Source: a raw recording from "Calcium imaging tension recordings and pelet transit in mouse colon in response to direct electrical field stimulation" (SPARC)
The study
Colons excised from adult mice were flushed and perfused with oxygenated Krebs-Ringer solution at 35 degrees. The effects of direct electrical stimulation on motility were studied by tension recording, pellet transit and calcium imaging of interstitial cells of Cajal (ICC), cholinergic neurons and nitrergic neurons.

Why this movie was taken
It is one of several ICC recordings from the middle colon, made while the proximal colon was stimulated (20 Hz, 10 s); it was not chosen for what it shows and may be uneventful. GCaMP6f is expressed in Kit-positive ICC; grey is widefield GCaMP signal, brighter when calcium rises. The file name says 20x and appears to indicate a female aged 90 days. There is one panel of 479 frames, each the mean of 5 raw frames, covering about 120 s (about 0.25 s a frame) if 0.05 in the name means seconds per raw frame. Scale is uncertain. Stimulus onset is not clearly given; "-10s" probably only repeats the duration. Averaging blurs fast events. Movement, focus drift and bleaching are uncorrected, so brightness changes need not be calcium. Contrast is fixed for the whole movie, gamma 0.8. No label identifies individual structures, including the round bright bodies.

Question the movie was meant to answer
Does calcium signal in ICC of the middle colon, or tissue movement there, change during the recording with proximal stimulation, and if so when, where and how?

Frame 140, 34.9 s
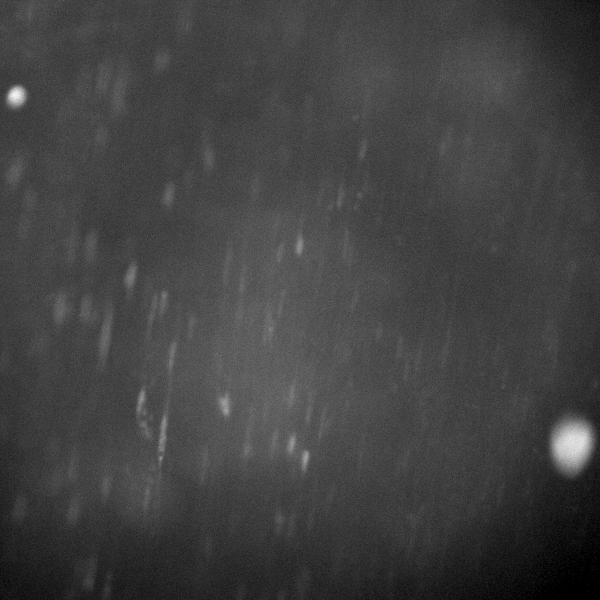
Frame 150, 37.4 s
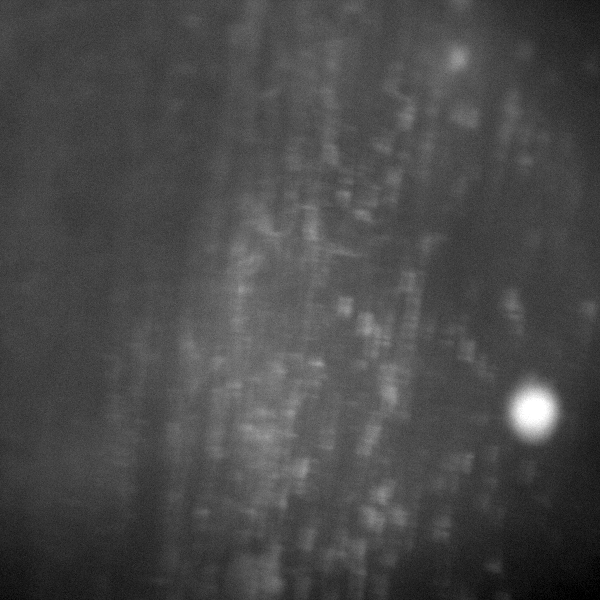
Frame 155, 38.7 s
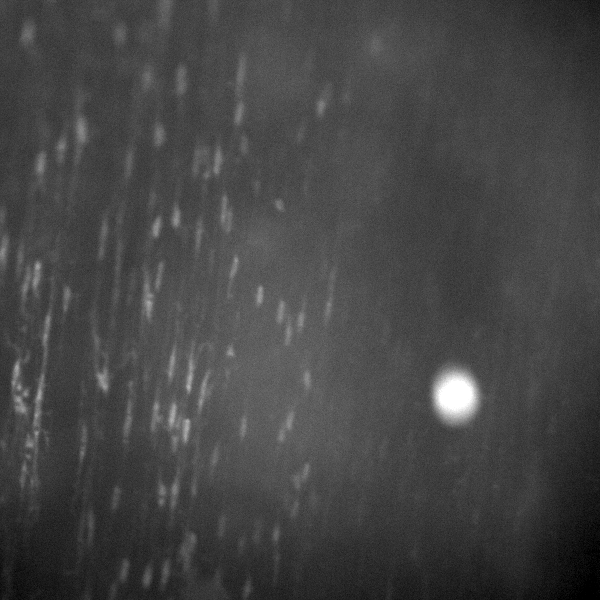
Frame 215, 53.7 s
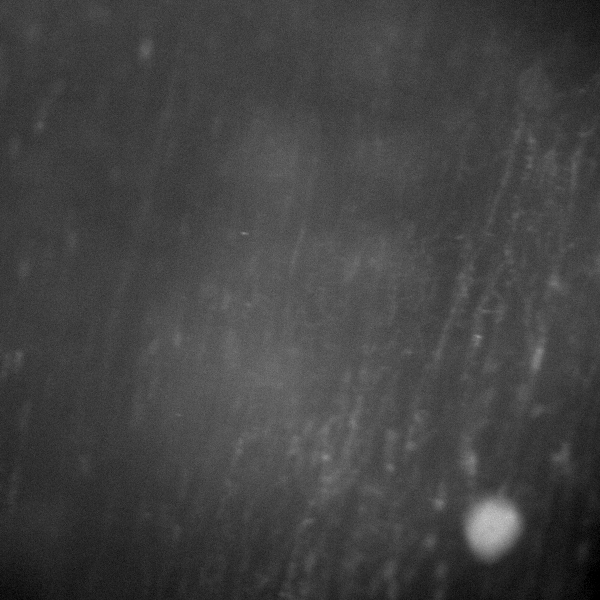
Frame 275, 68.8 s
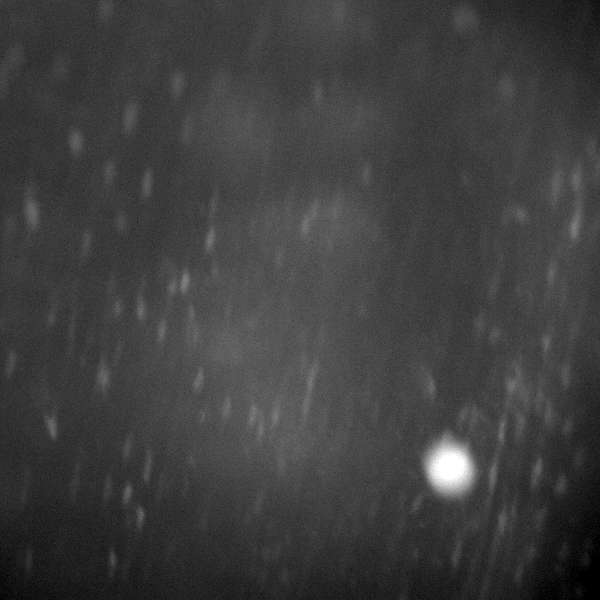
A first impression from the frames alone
ICC pacemaker switches to a lastingly shorter cycle while waves keep entering from the same edge. The notes time waves at 4.8-5.1 s apart until about 32 s. The next cycle is about 4.5 s, then cycles reach about 4.0 s at 54-66 s and settle near 4.2 s to the end. Direction does not reverse in the waves followed. The first short cycle ends with the wave of about 36 s, at or just before the large slide, so movement does not clearly cause it. The pace outlasts both the large movement and any 10 s stimulus. Inference: a leading site outside the field is held at a higher rate by lingering excitatory input, lost inhibition or stretch. The stimulus is not marked, so a spontaneous change stays open.

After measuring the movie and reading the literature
Gut pacemaker runs faster long after brief stimulation
In four of four recordings of mouse middle colon, the rhythmic calcium waves of the gut's pacemaker cells became about 15-25% more frequent around the large movement that followed a 10-second shock to the proximal colon, and were still about 10-17% more frequent when recording ended some 80 seconds after the shock, although no unshocked recording was available to prove the shock was the cause.

Interstitial cells of Cajal pace the colon with calcium waves about every five seconds. The first reader noted that this rhythm became faster part-way through one recording and stayed so. That holds, but its cause cannot be tested here: there is no unstimulated or drug-treated ICC recording.

Following the tissue with a bright round body that moves with it, wave intervals at a fixed tissue point average 4.89 s before 32 s, 4.04 s at 52-68 s, and 4.2 s from 74 s to the end. A periodogram without peak picking agrees, as does a second registration. The two halves of the baseline differ by only 3%. Averaging to 0.25 s frames cannot alias so slow a rhythm, and the wave width is unchanged.

One detail fails. The early start before the large slide depends on where it is timed: the same interval is 5.1 s at one tissue position and 4.4 s at another, and a later one is again 4.9 s. The change is secure only from about 50 s.

It repeats in the three other ICC movies, 4 of 4 in all, also in windows that follow the tissue: 5.03 to 4.36 s, 4.97 to 3.89 s, 4.54 to 3.83 s. A step beats steady drift in 4 of 4, but the best step time varies (35.5-50 s), one baseline was already lengthening, and a gradual recovery is clearly favoured in only 1 of 4. Constant direction holds in 2 of 4: the leading side reverses in 22_0520 and the waves become nearly simultaneous in 22_0516, where they also become narrower.

A paper that probably describes these experiments puts the stimulus 30 s into a 20 frames/s video; nitrergic neurons in a sister movie begin to rise at about that frame, and large movement follows at 37-41 s. So the faster rhythm appears around the evoked contraction and is still present about 80 s after the stimulus.

I infer that stimulation or contraction leaves the pacemaker network more excitable, by lingering excitatory transmitter, reduced nitrergic inhibition or a mechanical effect elsewhere. Local stretch does not maintain it in the main movie: the distance between two bodies rose 2% at 85-95 s but was back to baseline at 105-120 s, with the rhythm still fast.

The nearest paper opened reports stronger, not faster, ripples for 30-60 s after propulsive contractions in rat colon; small-intestinal ICC show brief post-stimulus excitation. The passages read in the probable source paper give only the spontaneous ICC rate. Koh et al. 2022 could not be read. What remains new is the lasting rate rise: a reproducible new case of a known kind of after-excitation.

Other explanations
1. Tissue sliding (Doppler). For: shifts of hundreds of pixels at 37-50 s. Against: change present in tissue-following windows in 4 of 4 and at 95-120 s. About 2% for the lasting effect; likely contributor to odd intervals at 32-48 s.
2. Frame-rate change, or 5-frame averaging. Averaging to 0.25 s cannot alias a 4-5 s rhythm; each onset is uncertain by about 0.25 s but means over several cycles by much less. Wave width is unchanged in main and 22_0519, longer in 22_0520; AGAINST my reading of the clock, it is shorter in 22_0516 (1.67 to 1.46 s), so that movie alone does not exclude it. About 2%.
3. Slow drift (bath, light heating, indicator). For: no unstimulated control. Against: step beats linear drift in 4 of 4; two pre-stimulus halves agree within 1-3%; fastest part is mid-recording. About 8%.
4. Spontaneous change, or a spontaneous motor complex by coincidence. Against: same direction and window in 4 of 4. About 3%.
5. Lasting local stretch. Bead-pair distance in the main movie: 652.5, 650.6, 652.8 px before 37 s; 666.6 (+2%) at 85-95 s; 657.2 at 95-105; 648.8 at 105-120 s (3-9 frames each). The stretch is gone while the period stays 4.2 s, so local stretch does not hold the rate up in this movie (1 of 1 testable, one axis). Distension elsewhere is unmeasured.
6. Takeover by an intrinsically faster site. For: leading side reverses gradually in 22_0520, lag falls to about zero in 22_0516. Against: no reversal in main or 22_0519. About 30% that it contributes; compatible with the main explanation.
7. Stimulus current acting directly on middle-colon ICC. Against: electrodes on proximal colon; secure change comes after the stimulus. About 5%.

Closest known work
Nearest opened: PMC3618275 (passages read), rat whole colon: long-distance contractions are 'always followed by a period of high excitation in the proximal colon', with ripples of higher amplitude for 30-60 s. Same: the myogenic rhythm is enhanced for tens of seconds after a propulsive contraction. Differs: rat, proximal colon, contraction amplitude not rate (ripple frequency called quite constant within a preparation), no ICC calcium. Left as new: the lasting rise in ICC wave rate, in mouse middle colon.
PMC5889480 (passages): small-intestinal ICC-DMP; EFS gives brief inhibition, then a strong post-stimulus rise in calcium transients, reduced by atropine. Differs: stochastic events over 5 s after a 5 s train, not pacemaker waves over 80 s.
PMC11937701 (passages): same preparation; baseline ICC rate agrees; no post-stimulus ICC rate in passages read.
PMC6416298 (passages): TTX, L-NNA, ODQ raise colonic ICC-IM calcium firing; differs: drugs, stochastic firing.
PMC7806270 (passages): colonic ICC-SM waves about 15/min; no nerve stimulation in passages read.
PMC7040375 (passages): mouse colon motor patterns; no match seen.
Koh et al. 2022 PNAS (post-stimulus responses originating in ICC) is cited in PMC11937701 but was not found or read; it may be close.

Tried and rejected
First motion script failed on an unsupported argument, replaced in a check. The 40-50 s intervals were inspected for the exact onset and rejected as unreliable. A long interval near stimulus onset in 22_0519 (26.4 to 32.7 s, 6.3 s) suggested stimulus-evoked inhibition; rejected as general because it is 5.3 s in 22_0520, 4.5 s in 22_0516 and 4.9-5.1 s in the main movie centre (1 of 4). Same entry edge in all movies: fails in 2 of 4. A slow exponential-like recovery: favoured by AICc clearly in only 1 of 4. First bead-pair measurement misidentified objects after 100 s; repeated with a position constraint, which removed the apparent lasting stretch. ChAT pixel threshold gave no crisp stimulus onset; nNOS did.

